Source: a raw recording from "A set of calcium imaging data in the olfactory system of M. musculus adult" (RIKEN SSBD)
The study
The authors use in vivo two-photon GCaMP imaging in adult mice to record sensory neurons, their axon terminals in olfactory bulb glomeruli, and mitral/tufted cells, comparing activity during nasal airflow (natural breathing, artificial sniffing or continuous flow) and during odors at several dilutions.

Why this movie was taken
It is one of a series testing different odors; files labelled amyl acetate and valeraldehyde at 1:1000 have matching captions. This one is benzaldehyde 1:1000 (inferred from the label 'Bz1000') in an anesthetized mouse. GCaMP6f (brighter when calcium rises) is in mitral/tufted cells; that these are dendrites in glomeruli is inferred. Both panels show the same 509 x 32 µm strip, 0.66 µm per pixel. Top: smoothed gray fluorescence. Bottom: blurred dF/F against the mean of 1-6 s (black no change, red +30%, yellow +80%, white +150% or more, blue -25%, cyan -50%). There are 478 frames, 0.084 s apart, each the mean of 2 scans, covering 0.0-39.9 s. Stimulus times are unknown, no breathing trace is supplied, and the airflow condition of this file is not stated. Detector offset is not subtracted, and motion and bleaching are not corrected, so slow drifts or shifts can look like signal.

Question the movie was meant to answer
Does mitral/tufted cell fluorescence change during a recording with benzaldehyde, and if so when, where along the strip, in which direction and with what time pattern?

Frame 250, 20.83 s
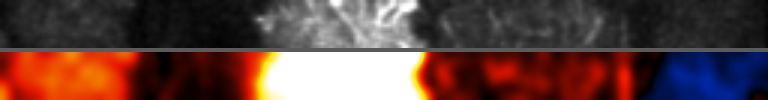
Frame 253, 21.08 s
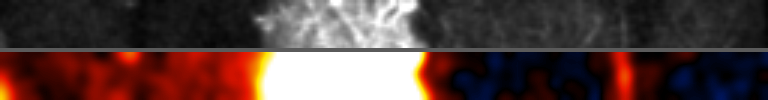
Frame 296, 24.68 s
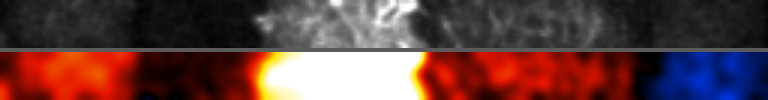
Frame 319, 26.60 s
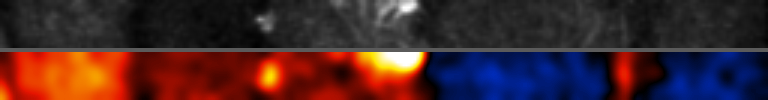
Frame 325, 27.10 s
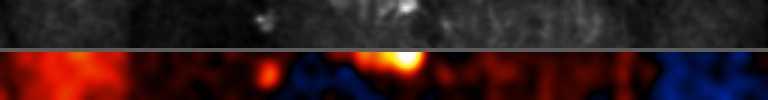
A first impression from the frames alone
One glomerulus fires once early in the odor, then loses its spontaneous bursts for about 10 s. Seen: the end tufts burst to about 20% near 17.1 s, together with the fibre-rich tufts and about 1 s after the middle response began. They then sit about 6% below their mean without a clear burst until 27.67 s. Their longest earlier silence was 1.6 s. The silence begins about 1-2 s into the response and ends about 1.5 s after the middle collapse begins, so it starts and stops late. Inference: slow suppression, perhaps accumulating inhibition or reduced sensory input, rather than instant lateral inhibition. Recovery argues against bleaching. Loss of events is stronger evidence than the small fall in level, which focus could mimic.

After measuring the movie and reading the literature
One smell relay falls nearly quiet during odor
In one recording, while an odor strongly excited one relay station in the mouse smell centre, an unexcited station at the strip's end lost its usual large calcium bursts for about 10 seconds, and in its three last or remaining bursts one half of the station barely took part.

What cannot be tested comes first. There is no second benzaldehyde trial, no clean-air trial and no breathing trace, so cause and repeatability are open; everything below is one glomerulus in one trial.

Seen: a middle glomerulus responds from 16.14 to 26.43 s. The end glomerulus, not driven by this odor, normally makes about one large calcium burst per second. It makes 18 above 15% in the 16 s before, none in 17.5-27.4 s, and 10 in the 12 s after. Its 47 pre-odor bursts in three movies leave no inter-burst gap over 2.17 s. Its sniff-rate component falls about threefold while that of two other territories rises. The first reader's observation holds.

Against it: the quiet is partial. Small events continue at 0.61 against 1.5 per second, and another territory had a 6.46 s gap before odor. Support from the left glomerulus under the other two odors is weak: rates and levels fall, but p is about 0.06 in each, one odor gap is shorter than before odor, the other shorter than after it, and levels stay low afterwards.

Timing is less simple than 'late'. The burst at 17.1 s is one-sided, 9% near and 55% far; of 56 bursts compared, 50 have sides within 2-fold and none but this one exceeds 2.3-fold. All three far-side peaks in the odor leave the near side at or below 9%. The near side thus lacks large bursts early, but its small events keep their usual count until 18 s. Fast loss of large bursts in part of the territory and slow suppression overall both remain possible. So does a boundary between two glomeruli, though the sides correlate at 0.88-0.90 before odor.

Could the processing have made it? Frames are means of two scans of one narrow plane, smoothed, with gamma and an unknown black level. These alter percentages, and averaging over an area hides single dendrites, but they act alike before, during and after. The separately computed dF/F panel shows the same trace and the same one-sided burst. Shift is at most 0.2 pixels. Signal from outside the plane cannot be excluded.

Inferred: odor-evoked suppression of ongoing activity, by bulb inhibition or lower sensory drive. The nearest opened paper, PMC11908152, reports suppressed mitral/tufted glomeruli with an odor set that includes benzaldehyde; PMC8059884 reports them under anesthesia. What is left is a clear single example and one unusual burst. I score it low.

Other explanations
(a) Chance lull, about 4%: against, 47 bursts without a gap over 2.17 s, circular-shift rank 5 of 478. For: a 6.46 s gap in the tuft territory.
(b) Focus or motion, about 5%: shift at most 0.2 px, pattern correlation 0.97, adjacent tufts rise. Could add to the fall in level.
(c) Breathing or airflow change, about 10%: the rhythm grows in l2 and the tufts, against a global stop; a change that only this glomerulus reads is not excluded.
(d) Within the main explanation, lower firing of this glomerulus's own sensory neurons (inverse agonism, antagonism): fits, untestable here.
(e) Two abutting glomeruli, about 30%, as the reason for the one-sided burst: pre-odor near-far correlation 0.88-0.90 and no sharp boundary speak against; opposite odor preference speaks for (amyl acetate far 2.87, near 1.49; valeraldehyde near 1.89, far 1.12; a check, where the valeraldehyde baseline included the onset frame).
(f) One-sided burst as an ordinary spontaneous one, about 15%: 1 of 56 bursts is this unequal.

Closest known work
Nearest opened: PMC11908152 (passages read): awake M/T glomeruli, odor set including benzaldehyde; 125 glomeruli of the decreasing type, suppression correlated with excitation in 18 of 27 preparation-odor pairings. Same: suppressed beside excited glomeruli. Differs: awake; levels, not burst or rhythm loss, in the passages read.
PMC8059884 (passages read): under anesthesia, suppressive M/T calcium in 1.8% of glomerulus-odor pairs (17% of significant responses). Same: suppression under anesthesia. Differs: no within-glomerulus timing in the passages read.
PMC6597857 (passages read): inhalation-linked suppression in 9% of mitral and 2% of superficial tufted responses. Differs: cells, single inhalations.
PMC5890244 (passages read): sister M/T cells of one glomerulus, about one-third excited first and one-third inhibited first. Differs: awake spikes, no dendrites.
PMC13116878 (passages read): basal activity partly airflow-driven; no odor-suppression test in those passages.
PMC3610170 (passages read): anesthetized vs awake M/T responses; nothing on burst loss there.
Economo et al. 2016 is cited; not opened.
Left as new: the loss of large bursts and sniff-rate component in one undriven glomerulus, and one one-sided burst; both single-trial, and not a new kind of effect.

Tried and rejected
Complete silence: rejected. Global loss of rhythm: rejected. Motion, black clipping, duplicate frames: no support. My earlier wording that the near part falls silent at once: narrowed to loss of large bursts. My earlier use of the left glomerulus as support: downgraded. The pre-odor max |L-R| of 0.99 and correlation of 0.95 in the valeraldehyde movie came from including the odor-onset frame; ending at 15.6 s gives 0.18 and 0.88. First registration attempt failed on an argument error and was rerun.

